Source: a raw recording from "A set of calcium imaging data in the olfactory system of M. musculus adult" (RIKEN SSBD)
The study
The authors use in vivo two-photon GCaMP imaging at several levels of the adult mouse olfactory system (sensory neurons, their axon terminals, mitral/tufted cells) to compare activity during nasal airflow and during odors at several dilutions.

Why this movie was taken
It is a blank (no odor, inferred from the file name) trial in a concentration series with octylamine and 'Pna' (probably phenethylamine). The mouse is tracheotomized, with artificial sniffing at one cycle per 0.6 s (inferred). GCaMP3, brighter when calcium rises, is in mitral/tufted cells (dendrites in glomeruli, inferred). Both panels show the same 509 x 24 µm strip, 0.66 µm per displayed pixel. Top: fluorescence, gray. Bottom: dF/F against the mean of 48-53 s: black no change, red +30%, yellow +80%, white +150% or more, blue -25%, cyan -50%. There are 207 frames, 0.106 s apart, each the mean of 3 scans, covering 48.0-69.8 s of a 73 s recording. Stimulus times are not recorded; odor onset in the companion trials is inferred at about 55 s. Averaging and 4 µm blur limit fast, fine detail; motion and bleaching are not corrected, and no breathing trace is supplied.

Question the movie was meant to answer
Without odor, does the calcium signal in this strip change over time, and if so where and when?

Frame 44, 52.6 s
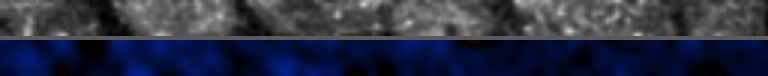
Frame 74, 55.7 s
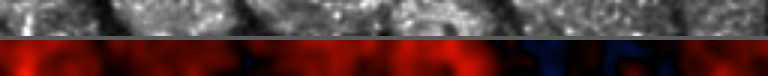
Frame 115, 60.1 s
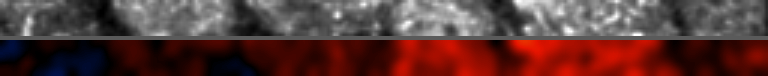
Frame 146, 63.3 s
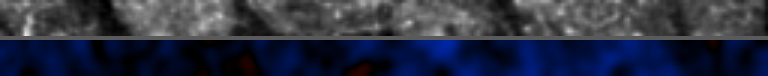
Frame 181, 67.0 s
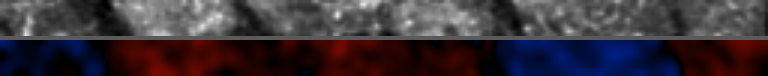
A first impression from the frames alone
The blank trial contains a glomerulus-specific, stimulus-length calcium episode. Seen: with no intended odor, the fourth and fifth glomeruli rise from about 56.2 s, crest above 30%, and fall to or below baseline by about 62.1 s, while the second keeps its usual swing. The onset and end match the response window noted in the companion odor trials. The pattern is not a scaled copy of those trials, because the third glomerulus joins at onset only here. Inference: something delivered with the blank (residual amine, another odorant in the line, or a valve-driven change of airflow) is more likely than spontaneous activity. If so, the blank is not a neutral baseline for the concentration series. A mechanical origin would mean that a small flow step can mimic an odor map.

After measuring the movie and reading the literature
A "no odor" trial shows an odor-length response
In the one trial labelled as containing no odor, four of six smell-processing units in a mouse's brain brightened for about six seconds, as long as the responses in four odor trials, so something (perhaps traces of odor, perhaps a change of airflow) probably reached the nose, although what it was could not be tested.

The tests that would settle the cause cannot be run: there is no valve or flow log, no second blank, no solvent trial and no long undisturbed recording. The one available test of leftover odor went against its simple form: none of the four odor trials, scaled or mixed, reproduces the blank. What follows rests on one blank in one mouse.

Mitral and tufted cells carry a glomerulus's output, and here their calcium follows each artificial sniff even without odor. A blank should show only that rhythm. In this one, four of six glomeruli rise for about six seconds. From the sniff starting at 55.47 s the first and fourth, and more weakly the third, brighten; the fifth and sixth join clearly one sniff later. The fourth and fifth average +20%, the third and sixth +7%, the second is nearly flat. The rise ends near 61.5 s. Image shift is negligible and the gray panel shows the same rise, so averaging, blur or the dF/F step did not create it. The observation is real. I correct its onset for the fourth glomerulus, and add that the first flickers on, is suppressed, and bumps at the end (8.3%, against 3.6% by chance).

Its length and timing fall in the window of all four odor trials. I infer that something switched in the blank (about 88%). Spontaneous activity is less likely, but prior record is short.

The cause is untested. I lean to chemical delivery, about 50%. The fifth glomerulus is the strongest responder in all four odor trials and gives more at 'Pna' 1:2700 than at 1:300; in the blank it builds more slowly than in any odor trial. Amine glomeruli can be extremely sensitive, and the nearest paper I opened used clean-air trials to catch contamination (PMC6056506). Against this, the first glomerulus falls where every odor raises it, the third rises at onset only here, and the closest odor map is octylamine's while the aftermath resembles 'Pna'. "Residual amine" is therefore not shown.

A change of airflow, about 25%, fits the first-sniff response and the unchanged sniff phases, but not the steady second glomerulus; in one rat study blanks evoked nothing. A masked switching response is a bare lead: its dilution trend holds for both odors only in the third glomerulus.

The likely source paper could not be read. What remains new is the pattern in this single blank. This trial should not serve as a zero reference without the log or repeats.

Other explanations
Valve-driven change of airflow or pressure (about 25%). For: g1, g3 and g4 respond in the first sniff; g1 marks both start and end; sniff phases are preserved. Mammalian sensory neurons are reported to be mechanosensitive (cited) and mitral firing changes with deodorized flow. Against: g2, the most sniff-modulated, keeps its swing; g5, the least sniff-modulated, responds strongly and late; in one rat study blanks evoked nothing. A flow transient followed by chemistry is compatible and cannot be separated here.

Mislabelled or miswired trial (about 13%). The blank label is inferred from the file name. Against: matches 0 of 4 odor trials opened. For: other dilutions of the series were not available.

Spontaneous or arousal-related activity (about 9%). Against: sharp edges, about 6 s, timing. For: only one blank, about 7 s of prior record per movie, and 0-48 s unseen.

Motion, focus, bleaching or display artefact (about 3%). Against: negligible shift, signal in both panels, nearly flat g2 next to responders.

Displaced background odor on switching air sources would explain the g1 fall only; it is counted with the chemical cause.

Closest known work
Nearest opened: PMC6056506 (passages read; Dewan 2018). Same: amine odors, mouse bulb glomeruli, clean-air trials interleaved to detect contamination, parts replaced when seen; TAAR4 glomerulus EC50 for phenylethylamine 1.4e-11 M. Differs: the passages show no blank response pattern. Left as new: only the particular pattern and sniff-by-sniff order in this one blank.

- PMC3027679 (passages read). Same: tracheotomized rodent, imposed nasal flow, mitral recording. Differs: flow alters firing, but blanks evoked nothing.
- PMC9352350 (passages read). Same: blank and solvent controls, artificial inhalation, washing against carryover. Differs: sensory input; no blank episode in the passages read.
- PMC7073388 (passages read). Same: phenylethylamine, glomerular calcium. Differs: no blank response in the passages read.
- PMC7378796 (passages read). Same: sniff-locked activity without odor. Differs: continuous rhythm.
- PMC8691435 (passages read). Same in kind: clean-air pulses evoke glomerular patterns. Differs: honey bee. Cites Carey et al. for odorant-free responses in half of rat glomeruli; Carey was not opened.
- PMC8007577 (opened, no matching passage).

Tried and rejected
- Motion, duplicate frames, saturation: negligible.
- Blank as a scaled copy or non-negative mixture of 4 odor trials: rejected as an exact account.
- Bulk change of sniff amplitude or timing: not seen.
- Lingering octylamine alone: weakened. Both octylamine trials have a large g5 sniff swing before and after odor (8.7-9.0 and 13.0-13.4%); the blank has 2.7 and 2.5%. A 0.66 um field offset between these trials could contribute.
- Recording order from field drift: unresolved; all trials align within 2 displayed source pixels, so which odors preceded the blank is unknown.
- g1 end bump as a chance maximum: rejected in the blank (8.3 vs 3.6%); weak in 'Pna' 1:300 (18.6 vs 13.5% within its own plateau).
- A general "suppression fades with dilution" rule: fails for g4, and for g6 with octylamine.
- The z-above-4 onsets in a check use smoothed data; per-sniff values of a check are used instead. A check's last rows were cut off; checks replace them.

